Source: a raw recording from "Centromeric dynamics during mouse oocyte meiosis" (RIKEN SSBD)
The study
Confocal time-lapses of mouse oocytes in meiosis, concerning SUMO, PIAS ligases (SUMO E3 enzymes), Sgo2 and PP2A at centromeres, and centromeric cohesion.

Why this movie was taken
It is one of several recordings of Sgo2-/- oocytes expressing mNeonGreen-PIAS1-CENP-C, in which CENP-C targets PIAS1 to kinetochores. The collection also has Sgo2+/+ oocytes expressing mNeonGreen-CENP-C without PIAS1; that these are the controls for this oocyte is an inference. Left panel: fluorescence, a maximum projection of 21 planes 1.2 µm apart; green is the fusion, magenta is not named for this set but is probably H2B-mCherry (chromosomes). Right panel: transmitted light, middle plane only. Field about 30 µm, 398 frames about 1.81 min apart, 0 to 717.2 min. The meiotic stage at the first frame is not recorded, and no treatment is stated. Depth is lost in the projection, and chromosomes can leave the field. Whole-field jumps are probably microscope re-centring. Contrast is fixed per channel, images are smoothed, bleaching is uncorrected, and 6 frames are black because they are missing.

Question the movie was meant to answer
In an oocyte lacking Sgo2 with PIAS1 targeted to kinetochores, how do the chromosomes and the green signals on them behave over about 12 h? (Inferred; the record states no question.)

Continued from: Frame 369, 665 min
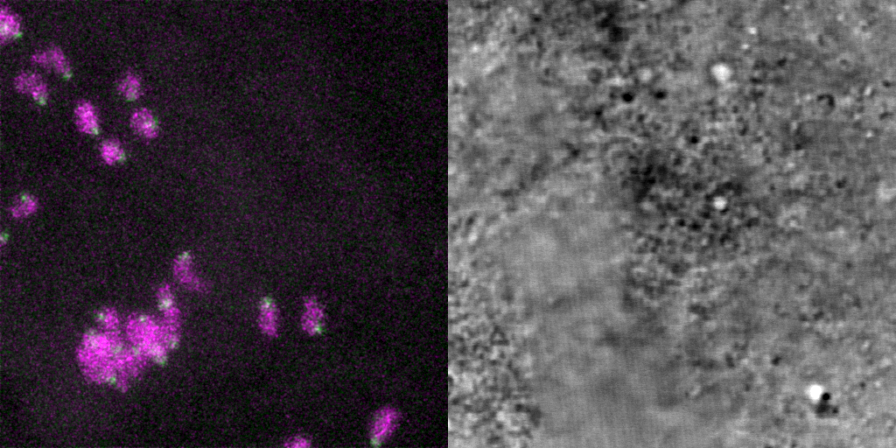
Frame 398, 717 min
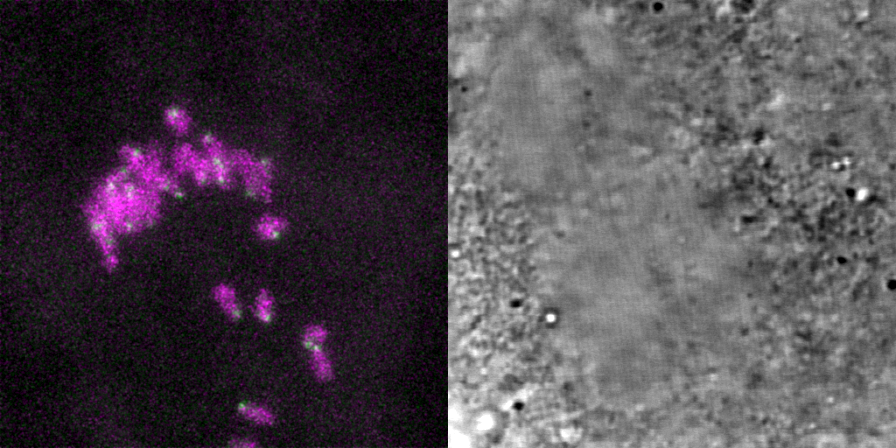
The oocyte ends the recording in its meiosis II-like arrest, with chromosomes that repeatedly regroup but never form a lasting plate. The central cluster draws into a narrow band with mNeonGreen-PIAS1-CENP-C foci along it at 674 min, becomes ragged by 683 min, packs into a lump by 699 to 708 min and opens into an arc by 717 min. Spindle tilt probably contributes, but unstable kinetochore attachment could also remodel it.

Around the cluster, single-focus rods change position, sometimes lying on both sides and more than 10 µm away. They probably drift because chromatids without sisters cannot biorient, although rods leaving the field or focal range prevent following each one. At 717 min, two bodies meet with foci near their junction: a surviving dyad or two touching chromatids.

No two sets part, so anaphase II is not seen, consistent with the arrest of unfertilized mouse oocytes. PIAS1 targeting thus appears not to restore full sister protection without Sgo2; whether it helps partially needs the matched controls.

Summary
In meiosis I, spindle microtubules pull homologous kinetochores apart while arm cohesion holds each bivalent together. Sgo2 normally protects centromeric cohesion so that sisters stay paired until meiosis II. In this Sgo2-/- oocyte, roughly 18 to 20 bivalents were scattered at 0 min, became bioriented by about 90 min and packed into a metaphase I plate by 121 min. From about 125 to 208 min the spindle probably tilted and rocked, with bivalents still intact. Between 213 and 222 min they came apart into roughly 35 to 40 bodies, and at 229 min one probable homolog set dropped out of the imaged depth. The remaining set clumped, then dispersed by 307 min into clusters and small, single-focus bodies. From about 320 to 580 min the view mostly showed chromosomes probably in a large first polar body, which stopped moving apart after about 363 min. The oocyte's own chromosomes, back in view from about 582 min, regrouped without forming a lasting plate or entering anaphase II.

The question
The movie answers this partly. Bivalents align and hold together through metaphase I (0, 197 min), with mNeonGreen-PIAS1-CENP-C foci at many opposite ends. After anaphase I, scattered bodies (307 min) and single-focus rods (582 to 717 min) suggest that many sisters had separated prematurely, as reported for oocytes lacking Sgo2 (PMC5612927). Companion Sgo2-/- oocytes with the same fusion also scatter such small bodies after anaphase I. The fusion spreads over chromatin at anaphase I, leaves it between about 283 and 293 min, and persists in foci on the oocyte's chromosomes to the end. When sisters part is unresolved: doubled foci at 217 min are suggestive, but projection, overlap and field changes prevent counting or following each chromatid. PIAS1 targeting apparently does not restore full protection; any partial benefit or harm requires matched controls.

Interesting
1. Faint fusion signal lies beyond the chromosomes from the start, flanks the plate most clearly from 184 to 213 min, then fades as anaphase begins. An Sgo2+/+ oocyte with CENP-C alone shows similar patches on both sides of its plate, also lost at anaphase, so PIAS1 is probably not needed for them. Their presence is fairly sure, their polar location moderately so. Co-image a pole marker.

2. Fusion spreads from foci over chromatin around anaphase I (220 to 240 min) and leaves it as the chromosomes disperse. In one CENP-C-only Sgo2+/+ oocyte, the foci stay discrete with little rise over chromatin while the sets separate, so the PIAS1 part or the genotype might matter. Changing Cdk1 activity is another guess. The redistribution is clear despite blur; the cause is not. Track fusion in single planes with a Cdk1 reporter and with CENP-C alone in Sgo2-/- oocytes.

3. Chromosomes in the probable polar body stay joined by a thread (396 min) and gradually lose their fusion, while the oocyte's, in the same field at 582 to 585 min, keep bright foci. The polar body may lose kinetochore binding or fusion supply and carry tangled chromatin. The contrast is sure, the compartment fairly so. Use a membrane marker, kinetochore immunostaining and tests for DNA bridges with topoisomerase II perturbation.

